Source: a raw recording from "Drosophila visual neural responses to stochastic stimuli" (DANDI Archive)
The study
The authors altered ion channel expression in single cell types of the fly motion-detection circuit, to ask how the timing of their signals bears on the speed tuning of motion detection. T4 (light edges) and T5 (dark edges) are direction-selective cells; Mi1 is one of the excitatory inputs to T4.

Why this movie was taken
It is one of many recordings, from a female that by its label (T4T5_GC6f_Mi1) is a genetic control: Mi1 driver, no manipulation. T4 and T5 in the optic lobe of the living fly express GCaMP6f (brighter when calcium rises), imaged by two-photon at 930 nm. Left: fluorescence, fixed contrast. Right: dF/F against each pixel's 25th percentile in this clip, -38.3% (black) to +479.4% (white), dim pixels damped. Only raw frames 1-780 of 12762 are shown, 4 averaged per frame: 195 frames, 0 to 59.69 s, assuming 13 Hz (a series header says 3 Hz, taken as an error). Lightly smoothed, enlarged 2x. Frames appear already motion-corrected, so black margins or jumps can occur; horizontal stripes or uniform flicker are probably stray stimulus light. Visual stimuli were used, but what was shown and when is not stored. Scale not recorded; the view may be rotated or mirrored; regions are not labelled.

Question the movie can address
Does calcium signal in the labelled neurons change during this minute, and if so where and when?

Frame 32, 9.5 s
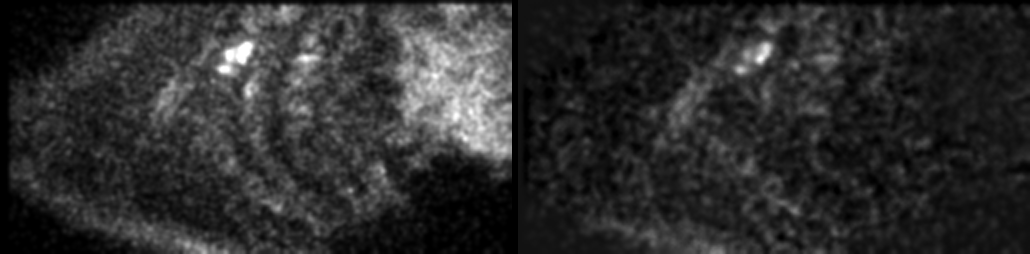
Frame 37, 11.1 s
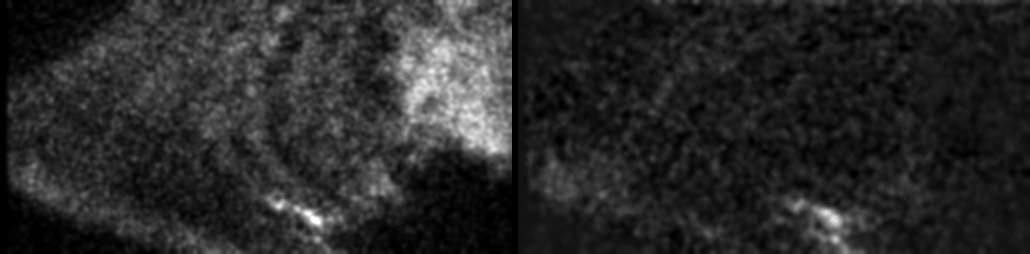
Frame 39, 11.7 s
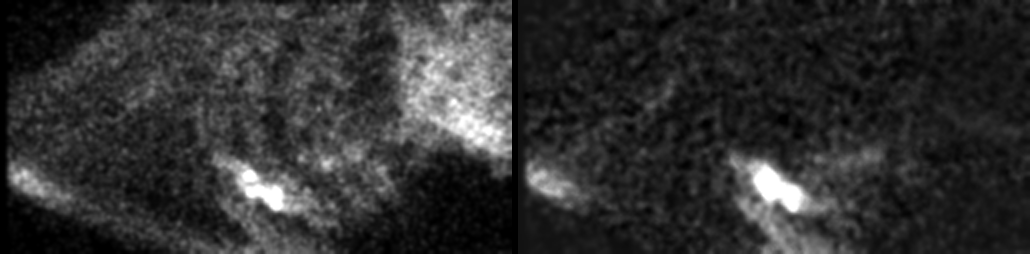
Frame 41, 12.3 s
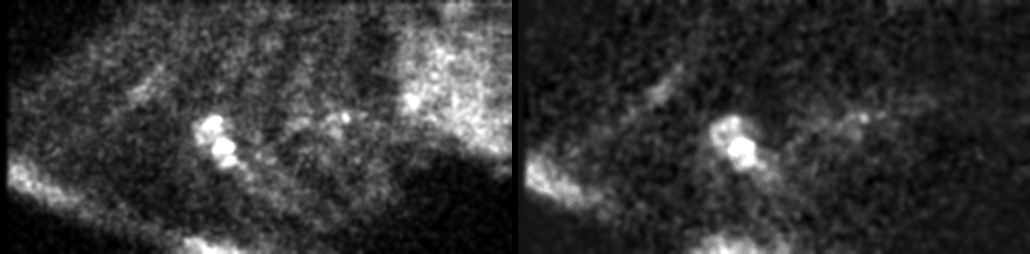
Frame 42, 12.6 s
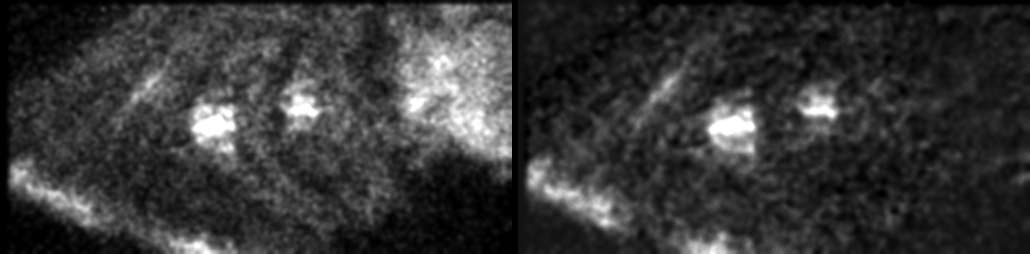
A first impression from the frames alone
The second burst looks like the first played backwards in time. In burst 1 the order is upper patches (about 9.5 s), lower terminals (about 11.1 s), mid-band terminals (12.6-12.9 s). In burst 2 it is mid-band (33.8-34.2 s), lower end (35.4-35.7 s), upper patches (about 37.2 s). Each matched pair of times sums to about 46.7 s, so the intervals as well as the order reverse. The notes treated the upper response at 36.6-38.2 s as a separate lingering event; here it is the predicted mirror of the opening at 9.5 s. This strongly suggests one spatial trajectory traversed in both directions, and it ties each site to a position on that path. Inference: response latency and GCaMP6f delay should shift the mirror point equally at all sites, so residual departures could reveal direction-dependent delays, which matters for a study of timing.

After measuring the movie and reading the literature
Second burst retraces the first in reverse order
In a fly's motion-detecting neurons a main sweep of activity along the brain map is retraced in the opposite order about 24 seconds later, in this fly and in two of five others, as expected if something on the screen moved one way and then back.

Two tests the claim needs could not be run: alignment to the stimulus, which is not stored, and later cycles at full frame rate, because the clip holds 780 of 12762 raw frames averaged by four. The mirror is also incomplete: 13 of 21 burst-1 peaks and 13 of 17 burst-2 peaks at 16 sites find a partner. Several weak early burst-1 peaks, the top edge and the dendrite-like band do not.

T4 and T5 cells form a map of visual space, with terminals sorted into four lobula plate layers by preferred direction (PMC5582866). An object crossing one way and then back should light the map in opposite orders.

The main sweep does this. In burst 1 it climbs from the lower end of the terminal arcs at about 11.1 s to the middle at about 13.0 s; in burst 2 it leaves the middle at about 33.8 s and reaches the lower end at about 35.2 s. Reversing burst 2 in time gives a correlation of 0.59, against 0.33 for the best forward alignment, above all 200 displaced controls. Along the right strip the slope is -0.99 and the sum 46.60 +/- 0.09 s. The upper patches fit the same mirror time (9.55 and 37.02 s), but their event does not reverse internally by measurement.

It is not an identical replay. On the lower arc the left strip dominates burst 1 and the right strip burst 2, as direction-selective layers would. Many pixels nevertheless respond in both bursts, and the same-direction control supports a swap of cells only in other2; it failed in this movie and in other3. Layer identity is therefore inferred.

Two of five other flies show the same reversal, with sums of 45.8 and 45.9 s. A third is undecided, and two Tm3-Slo flies show no comparable bursts. In this fly the start of the third burst follows the first forwards.

Averaging by four blurs times to 0.31 s but cannot reverse a two-second sweep; drift is too small; the shared baseline affects both bursts alike; both panels come from one motion-corrected file. The excerpt does limit the evidence to one opposed pair per fly.

I infer opposite stimulus directions half a cycle apart. Direction-dependent delays are untested. The source paper could not be opened. The nearest opened paper, PMC8769539, uses closely similar imaging and establishes the map, so what remains is a guess at the unrecorded stimulus schedule.

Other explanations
1. Same cells replayed with equal response. Against: dominant strip switches in main. For: many pixels are active in both bursts, and other3 needs no displacement. About 0.05 as the full account.
2. Internally generated replay or travelling wave. Against: similar clock and mirror sum in separate flies. About 0.01.
3. Movement or registration artefact. Against: drift at most about 3 px; reversal in differently oriented planes. About 0.01.
4. Different stimuli (for example another edge contrast or path) whose order merely looks reversed. Against: slope -0.99 in the main sweep and mirror above all displaced nulls. For: unpaired early burst-1 peaks and the gap before the upper event. About 0.03 for the main sweep, about 0.25 for the upper event.
5. Direction-dependent delays seen in residuals: not testable. Residuals of 0.1-0.3 s lie within one 0.31 s frame.

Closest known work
Nearest opened: PMC8769539 (passages): GCaMP6f in T4/T5 terminals, ON and OFF edges in eight directions, receptive-field centres and retinotopic tuning maps; layers A/B tuned front-to-back/back-to-front. Same preparation and map. Differs: no time-mirrored burst pair in the passages read.
PMC5582866 (passages): four subtypes, one per lobula plate layer by preferred direction, retinotopic neuropils. Predicts reversed order and layer swap; no such comparison in the passages read.
PMC5047565 (one passage): retinotopic, direction-dependent T4/T5 terminals; about diagonal motion.
Left as new: nothing biological; only the inferred stimulus schedule of this unlabelled recording.

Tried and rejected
Tests that could not be run: alignment to a stimulus record (none stored); later cycles and unaveraged frames (only raw frames 1-780 of 12762, averaged by four); direction-dependent delay.
Tests that went against the claim: mirror of the upper event alone; clean mirror in the dendrite-like band; full peak pairing, 13 of 21 and 13 of 17; same-pixel mirror in other6, still ambiguous after collapsing layers; same-direction amplitude control for a layer swap in main and other3.
Rejected: forward alignment of bursts 1 and 2; burst 3 as a mirror of burst 1; drift as the cause of the strip offset.

